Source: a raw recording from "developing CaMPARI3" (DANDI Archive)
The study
CaMPARI is a fluorescent calcium sensor that violet light converts permanently from green to red while calcium is high. Its fluorescence also dims reversibly on binding calcium. To develop CaMPARI3, the authors expressed CaMPARI1 and candidate variants in mice with viral vectors and compared them by two-photon imaging of living visual cortex.

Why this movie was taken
It is one of many recordings in that comparison. Mouse C10 (P60) received a local AAV injection of CaMPARI1; primary visual cortex, 120 µm deep by the recording's name, was imaged at 950 nm after photoconversion. Whether stimuli were shown is not stated. Left: fluorescence; active neurons should darken. Right: same area, fall below each pixel's 85th percentile in this clip, in noise units (1 black, 15 white), so dimming is white. 150 frames, 0–39.73 s, about 0.27 s apart, each averaging 8 raw frames; smoothed in time (0.40 s) and space. Excerpt of raw frames 1899-3098 of 9640, placed using the authors' traces, not at random. Motion and bleaching are uncorrected; noise, tissue movement, stray light or vessel shadows can also appear on the right. Scale not recorded; orientation may be rotated or mirrored.

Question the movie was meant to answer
Does CaMPARI1 fluorescence change over time in this field, where and when, and can any change be told apart from noise or movement?

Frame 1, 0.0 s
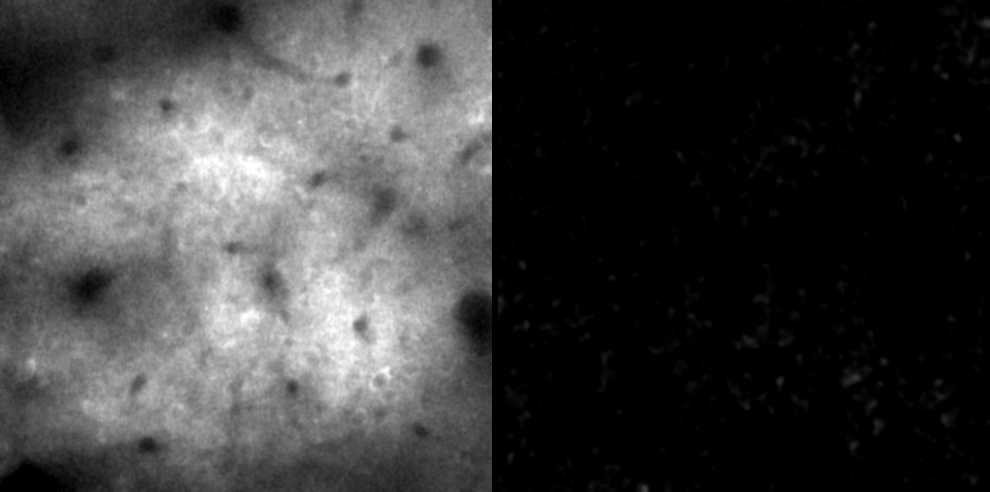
Neurons in upper visual cortex of this mouse, probably superficial layer 2/3 at 120 µm, are expressing CaMPARI1 from a local viral injection. Their intermingled dendrites and axons form a bright, nearly continuous neuropil, in which a few cell bodies appear as small rings, probably because the sensor fills the cytoplasm but is sparse in the nucleus. Blood vessels carry no sensor and absorb light, so they probably account for most of the dark round and elongated gaps; broader shading at the edges may reflect overlying vessels or weaker expression.

When a neuron fires, calcium enters through voltage-gated channels, binds the sensor's calmodulin and dims it; pumps and exchangers then clear the calcium and brightness returns. Violet light has already been given, so what is followed here is this reversible dimming, not new conversion. The recording asks whether such dimming can be detected in single cells or across the neuropil.

At this moment the tissue looks close to its calcium baseline. The dimming map is almost black, with only faint, scattered flecks in the neuropil, none clearly outlining a soma or a process. They are as likely noise or slight tissue movement as activity. A single frame cannot show that the neurons are silent, only that no strong, coordinated calcium rise is evident.

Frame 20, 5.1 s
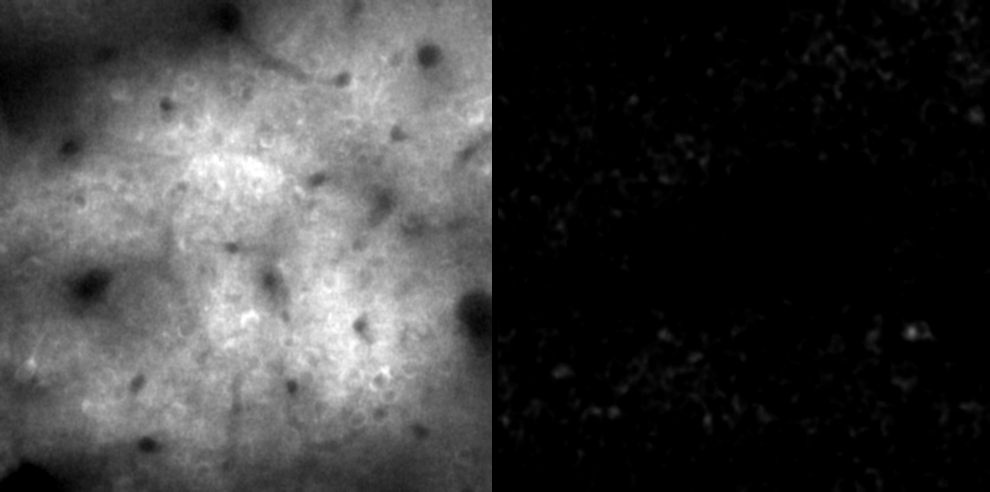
Two small patches of tissue, each about the size of a cell body, now dim, most simply because one or a few neurons in each have taken up calcium. Both appear faintly at about 3.5 s and peak near 4.3 s, about 9% and 7% darker than their surroundings. At 5.1 s the one near the large field-edge vessel persists and curls around a darker centre, while the other, on the opposite side of the field, has weakened. Lasting about two seconds in the same place sets them apart from the opening flecks, which mostly faded within a second and so were probably noise. A burst of spikes could produce such a slow signal, as calcium accumulates and is cleared, but neither patch clearly outlines a whole soma in the fluorescence.

Faint dimming also becomes widespread. Fluorescence falls by about 1% across most of the field between 4.3 and 5.1 s, and by about 2% in the middle. The middle still looks quiet in the dimming map only because it starts well above its own reference level. Shared neuropil activity could begin this way, but a change in blood volume or scanning brightness is equally possible.

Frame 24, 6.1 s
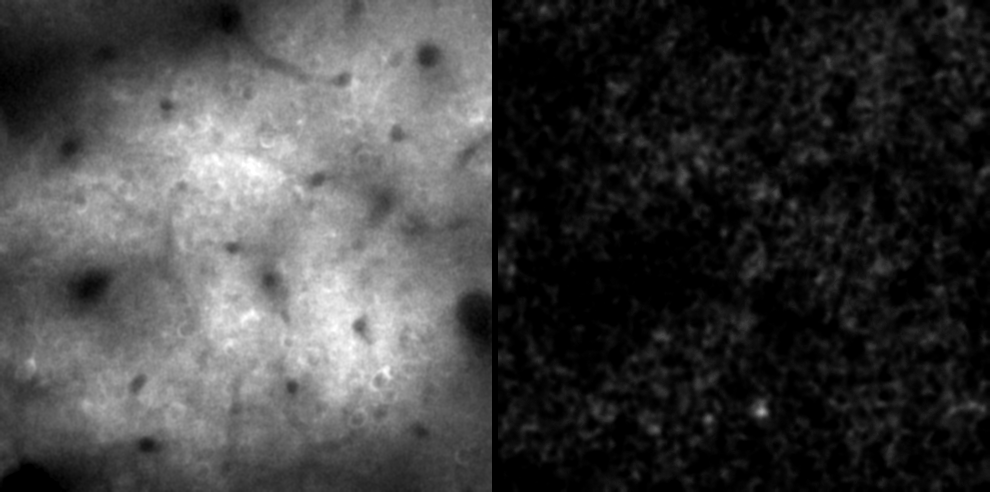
The neuropil now dims across the whole field, as if calcium is rising in many dendrites and axons at once, and it dims hardest in the middle. Between 5.1 and 6.1 s fluorescence falls by nearly 5% in a central patch many cell bodies wide and by about 2% elsewhere, including around the large dark vessel profile opposite the first source. Such a build-up would suit pooled, asynchronous input; in other two-photon recordings of mouse visual cortex, neuropil signals stay coherent over at least 200 µm (PMC5519560). Blood is the main rival explanation: in the same layers, calcium-insensitive GFP also dims during visual gratings, because dilating vessels absorb light (PMC12119086). Cell-body rings keep their contrast relative to the falling brightness, so a focus shift is unlikely to drive it.

A compact, soma-sized spot is better evidence of local activity. It appears faintly at 5.3 s, strengthens by 5.6 s and holds its place through 6.1 s, probably reporting calcium entry into one neuron. The patch near the field-edge vessel is fading, as expected if its calcium is being cleared.

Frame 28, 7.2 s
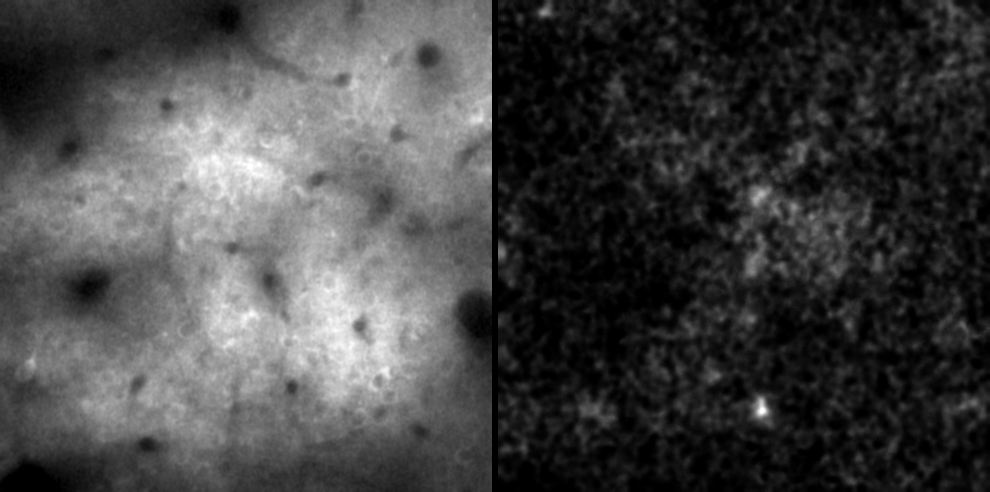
The soma-sized source first seen at 5.3 s keeps dimming, as if one neuron were still firing and calcium entered faster than pumps and exchangers could clear it. Its signal strengthens through 6.7 s to its strongest yet at 7.2 s, about 9% below its surroundings, without moving, and about two seconds of build-up is too long for random flicker. A narrow extension on one side could be a proximal dendrite, but the fluorescence shows no clear cell body there.

The neuropil response deepens in the central patch, between several vessel profiles in the middle of the field. It loses another 2.7% from 6.1 to 7.2 s, against less than 1% over most of the rest. This could be calcium rising in locally driven dendrites and axons, with a few denser spots that may be cells. The cell-body rings stay as well defined, relative to their surroundings, as before the episode, which argues against a focus shift. Dilation of overlying or nearby vessels could still darken the patch.

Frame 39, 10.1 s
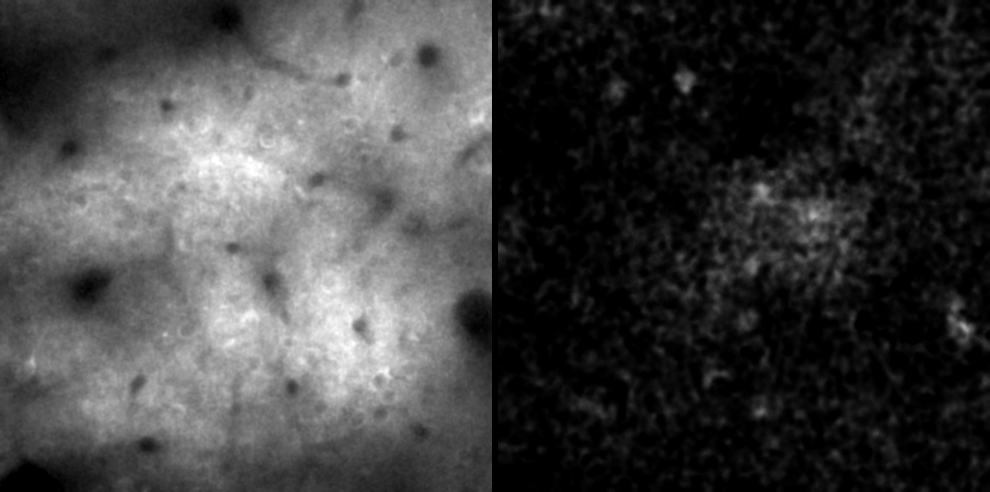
The widespread response is now subsiding, as if calcium is being cleared from much of the neuropil, while small groups of cells or processes stay active longer. The field is darkest near 8.5 s, about 4% below its starting level outside the patch and 11% inside it. The soma-sized source stays strong to about 8.5 s, weakens by 9.1 s and is faint at 10.1 s. This gradual return fits calcium being pumped out after firing slows, with the slow calcium release of CaMPARI1 possibly adding to it.

Within the central patch, compact foci peak at different times: one at about 8.3–8.5 s, two others nearer 9.1 s. Such staggering suggests separate neurons or dendrites and is hard to explain by one shared artefact, though none matches a clear soma. Two more spots, far from the patch, appear by 8.3 s and outlast the diffuse signal; one of them sits on a ring-shaped cell body in the fluorescence.

A curved streak strengthens along the margin of the large vessel cut by the field edge; vessel dilation is likelier there than neuronal calcium, and it could darken nearby tissue too.

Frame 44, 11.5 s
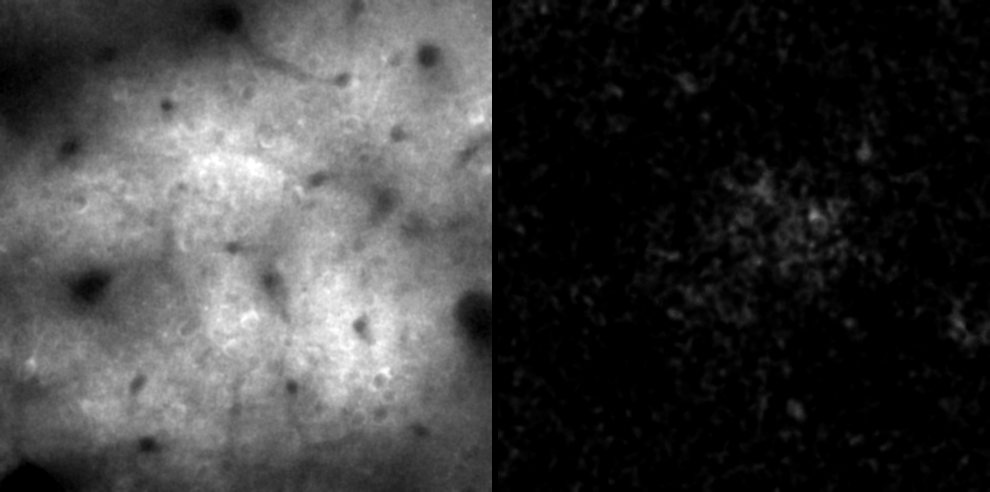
The neuropil is returning toward its calcium baseline, with recovery slowest in the central patch. The weak dimming across the outer field largely disappears by about 10.9 s, while the patch fades more gradually and is still visible at 11.5 s. Calcium clearance, perhaps with some continuing local input, would fit this sequence. The streak along the large vessel's margin fades too, so a blood-flow change relaxing at the same time could contribute.

Within the patch, two compact foci outlast most of their surroundings. Beside one, a small ring of dimming emerges from about 10.9 s; it may be a neuron's cytoplasm around a sensor-poor nucleus, although the fluorescence shows no clear matching soma.

Two other small sources strengthen while the background falls: one outside the patch from about 11.2 s, and one well away from it from about 10.9 s. They may be newly active cells or processes; the first lies against a bright ring-shaped cell body. Both are still faint and brief. Of the pair of distant spots seen earlier, the one on a cell body is only partly recovered.

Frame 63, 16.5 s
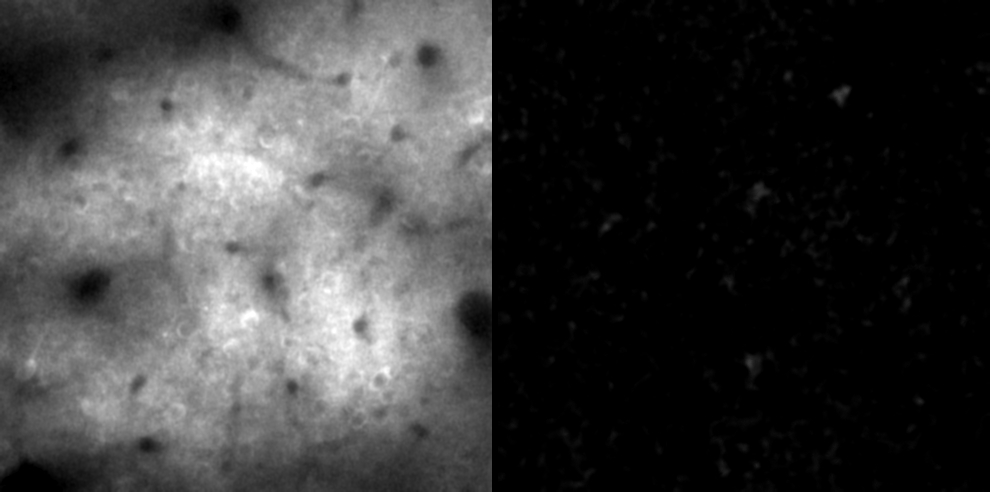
Most of the network has returned close to baseline, and calcium activity now appears as isolated, cell-sized events. The outer field recovers to within about 1% of its starting brightness by 13.1 s. The central patch all but vanishes from the dimming map, along with the ring and foci inside it, but its fluorescence remains nearly 5% below the start, so its recovery is incomplete. Calcium clearance could produce the field-wide return, but so could blood volume falling back.

The two doubtful sources now look more like real activity: one holds its place to about 12.3 s, the other, beside a ring-shaped cell body, to about 13.9 s, as the background falls.

New compact sources then turn on separately. The source near the field-edge vessel returns around 14–15.5 s. Another appears by 14.9 s and lasts through 16.5 s, and a third is visible at 15.7 and 16.5 s. One in the old patch re-emerges faintly at 15.7 s and strengthens, perhaps the same neuron firing again. One more peaks near 15.7 s and fades. Local, staggered dimming without the broad background is hard to explain by whole-tissue movement.

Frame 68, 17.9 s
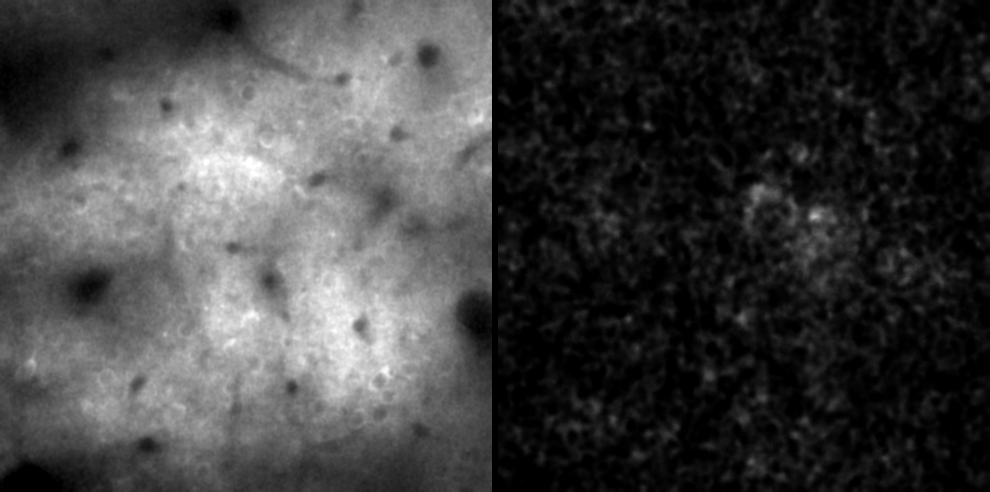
The cortex enters a second widespread dimming episode, about 12 s after the first began, as if shared network activity were again raising calcium in the neuropil. Fluorescence turns down soon after 16.5 s, and dimming builds through 17.9 s, strongest again in the central patch, which loses 2.2% from 17.1 to 17.9 s against 1.4% outside. Recurrence there favours a locally driven group of dendrites and axons, but the same blood-flow change could also be repeating. In awake mice, visual input or arousal can produce both.

Local sources behave differently: two isolated ones fade as the background rises, probably as their calcium clears, while the re-emerged focus strengthens and a compact neighbour intensifies from 17.3 s.

Beside the re-emerged focus, a ring forms by 17.6 s, two to three times wider than the cell-body rings. If it is the ring from 10.9 s, my single-soma reading was probably wrong; active processes or several cells around a quieter centre fit better.

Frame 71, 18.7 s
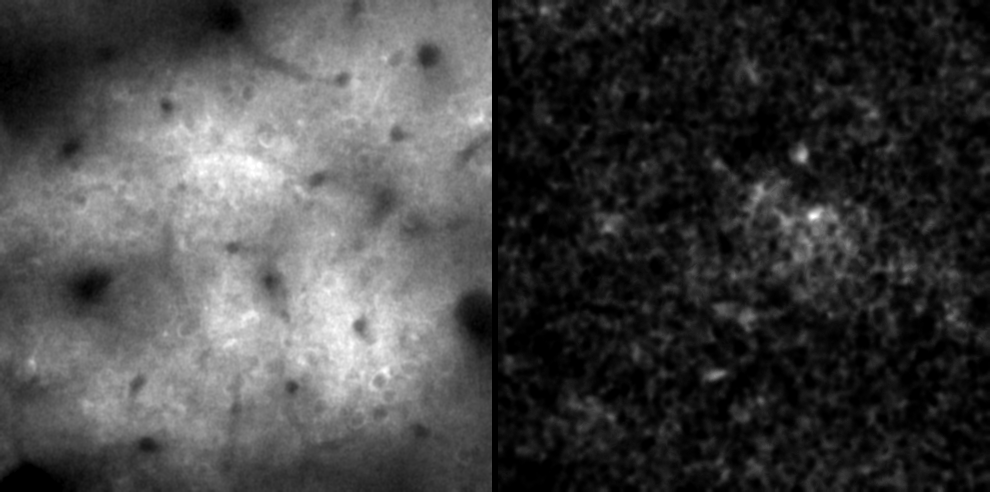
The second episode is still building, with neuropil dimming strengthening around the central focus, as if calcium were rising in more of the local dendrites and axons. The patch loses another 1.6% by 18.7 s, while the outer field loses about 0.6%. That shared, weaker part leaves a blood-flow change possible; the cell-body rings keep their contrast, so a focus shift is less likely.

Local sources add better evidence of activity. A soma-sized source just outside the patch goes from a faint, ring-like spot at 17.9 s to a compact, stronger one at 18.7 s without shifting, probably one neuron accumulating calcium over several spikes. The patch's strongest focus also holds its place and intensifies. Well away from the patch, a small elongated source emerges by 18.4 s and persists; it could be a process or part of a cell.

The wide ring breaks up: one side becomes a streak while the rest blends into the patch. This further weakens the single-soma reading and suits separate processes.

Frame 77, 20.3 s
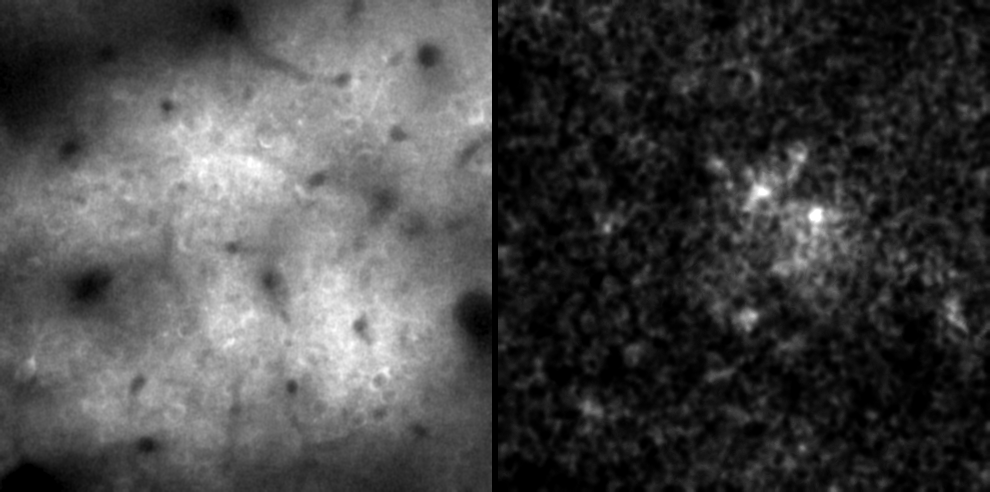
The second episode is resolving into a few sustained calcium sources within the active neuropil, rather than simply spreading: the patch still darkens by nearly 2%, while the outer field barely changes. A second focus in the central patch, diffuse at 18.7 s, condenses by 19.2 s and strengthens through 20.3 s, while the strongest focus stays bright and fixed. Their different onsets suggest separate neurons or processes, with calcium entry keeping pace with clearance. Another soma-sized source beyond the patch also becomes clearer and persists, where the fluorescence shows a bright crescent that may be part of a cell body.

The source just outside the patch behaves differently: it weakens after about 18.9 s and again looks ring-like, while a streak from it toward the patch grows from 19.5 s. This could be a soma recovering while its dendrite remains active, but a crossing process fits too. Well away, the elongated source fades almost completely, so its activity was probably brief.

Dimming also returns along the field-edge vessel margin, where, as in the first episode, vessel dilation is likelier, so blood absorption may still add to the wider signal.

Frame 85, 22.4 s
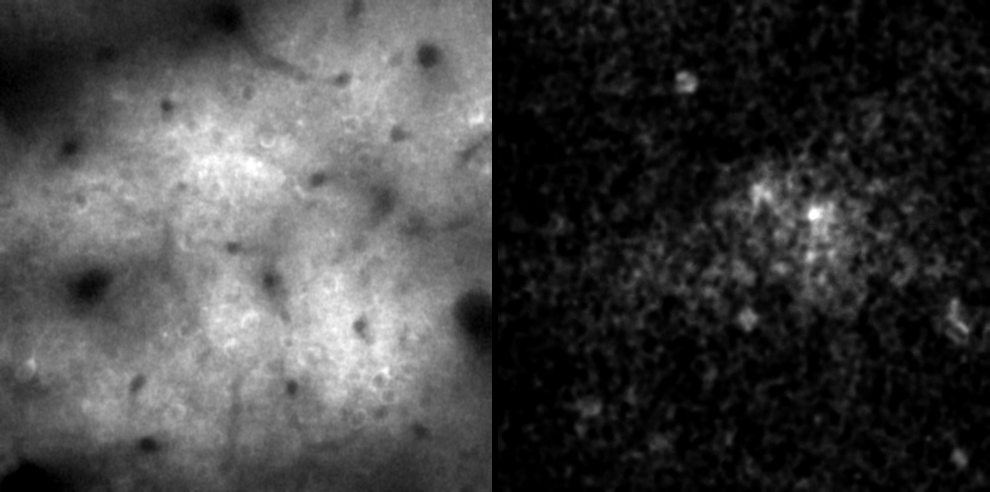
The active region is reorganizing rather than simply recovering: calcium appears to be clearing from some sources while other neurons or processes stay active. The second focus in the central patch holds to about 20.5 s, then weakens. The ring-like source just outside the patch and its streak fade together, nearly gone by 22.1 s, which suits one cell and its process. The strongest focus dips around 21.1–21.3 s and strengthens slightly again by 22.1 s, perhaps from renewed spiking, with a faint chain below it that could be a dendrite.

A soma-sized source well away from the patch emerges faintly at 21.3 s and strengthens in place through 22.4 s, while its surroundings quieten. It lies on a ring-shaped cell body in the fluorescence, at the site of one of the distant spots active around 8–10 s. A matching soma, a repeat at the same place and a rise against a recovering background make this strong evidence that one neuron is accumulating calcium again.

Neuropil dimming now stretches from the patch toward the large vessel profile as the outer field recovers. This could be activity in a local network, but the persistent streak at the field-edge vessel keeps a blood-flow change possible.

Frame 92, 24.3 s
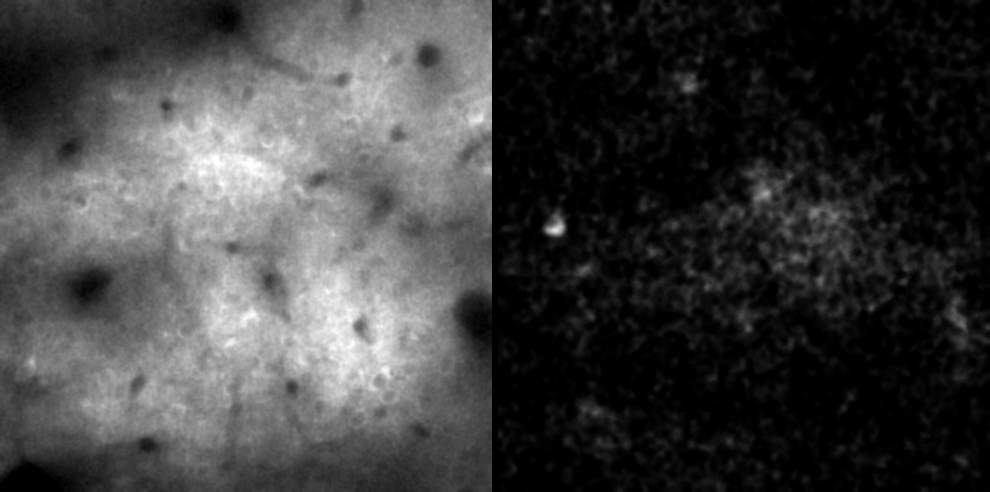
The central network is now releasing its calcium load while a separate neuron becomes active. Near the large dark vessel profile, well outside the patch, a source is faint at 22.7 s, ring-like by 22.9 s and a strong crescent from 23.5 s, still bright at 24.3 s, about 10% darker than its surroundings. A dim ring-shaped cell body with a dark, sensor-poor nucleus lies at this place in the fluorescence, and a short tapering extension of the dimming may be its proximal dendrite. Its rise while the background falls makes it the best evidence so far for single-cell calcium entry, probably from a burst of spikes.

The patch brightens by 2.4% from 22.4 to 24.3 s, four times more than the outer field. Its strongest focus fades into the neuropil by 24.3 s, whereas its neighbour stays compact, so the two probably have separate inputs or spiking. The soma-sized source that emerged at 21.3 s holds until about 24.0 s, then weakens. The field-edge vessel streak also declines, so a relaxing vessel may contribute to the broader recovery.

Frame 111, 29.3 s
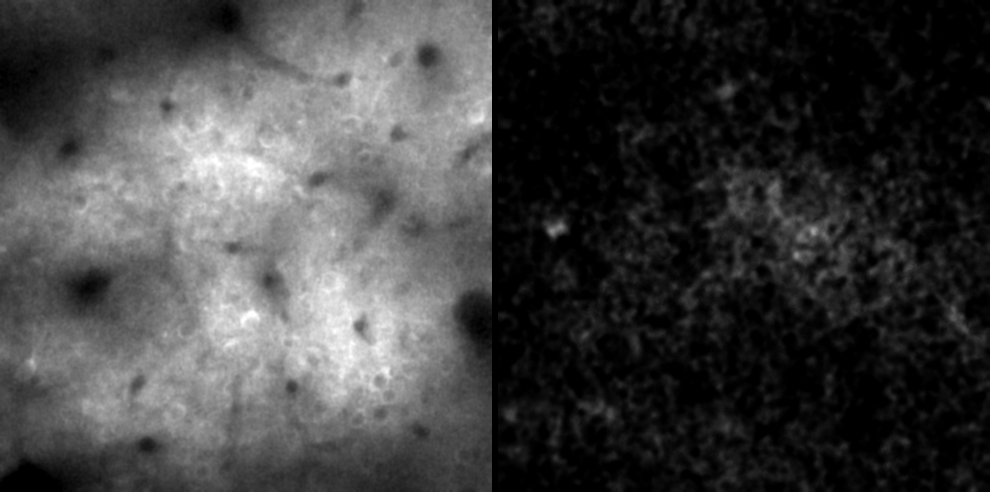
The neuron near the large dark vessel profile keeps a raised calcium load for about five seconds, then starts to recover. Its dimming eases slightly by 25.1 s, looks ring-like at 25.9 s, rises to its strongest near 27.5 s, about 15% below its surroundings, and has roughly halved by 29.3 s. This second rise without a shift in position suggests renewed spiking rather than one slowly decaying burst. The source near the field-edge vessel, first active at about 4 s, fires again at the same moment, reaching 8% at 27.5 s and fading over the next second or so. Both may have received a brief common input.

The central neuropil brightens until about 26 s but stays about 8% darker than at the start instead of reaching baseline, and the neighbouring focus disappears by 25.1 s.

From about 28.6 s fluorescence falls again, and by 29.3 s dimming strengthens in the patch, with two close foci, and returns faintly across the field. If it lasts, this would be a third episode, again about 12 s after the previous onset. Such spacing could reflect repeated stimuli or network activity, but slow vessel-diameter oscillations, near 0.1 Hz in other studies (PMC11023696), are also plausible.

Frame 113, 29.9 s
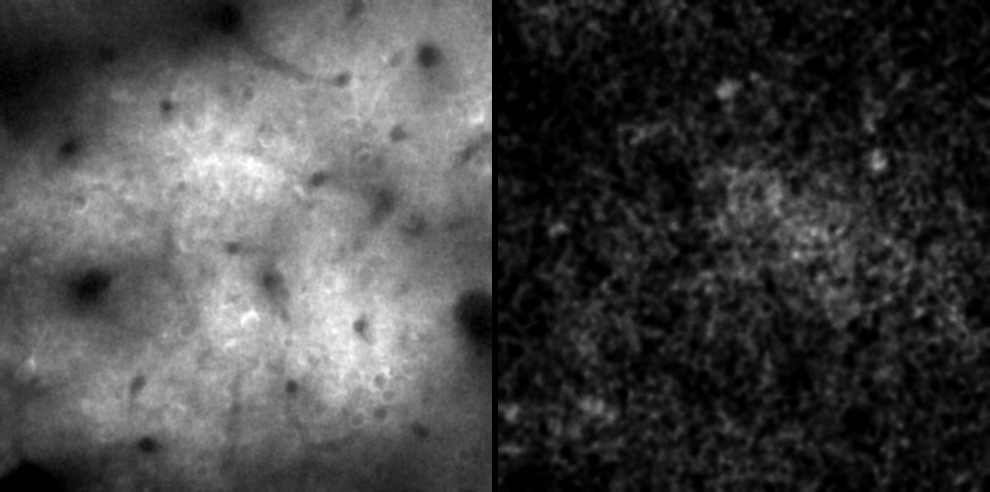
A third widespread dimming episode is now under way, continuing the roughly 12 s recurrence. This time the new fall is nearly even: from 29.3 to 29.9 s the central patch loses 1.4% and the outer field 1.2%, including about 1% in the shaded field corner. The patch looks strongest in the dimming map mainly because it entered the episode already darkened. Calcium rising in dendrites and axons everywhere could do this, but so evenly shared a fall suggests that blood absorption or a brightness change contributes to the diffuse part.

Individual sources diverge against this background. A soma-sized source beyond the patch, barely visible at 29.3 s, is clear at 29.6 s and compact and strong by 29.9 s, probably one neuron taking up calcium during a burst, though it still needs to persist. It lies on a dark-centred profile, perhaps a cell body, beside a brighter ring. A second distant spot turns on at about the same time, also on a dark-centred profile, while the patch's two close foci lose contrast as the neuropil around them dims.

The neuron near the large dark vessel profile keeps recovering, as its calcium is cleared.

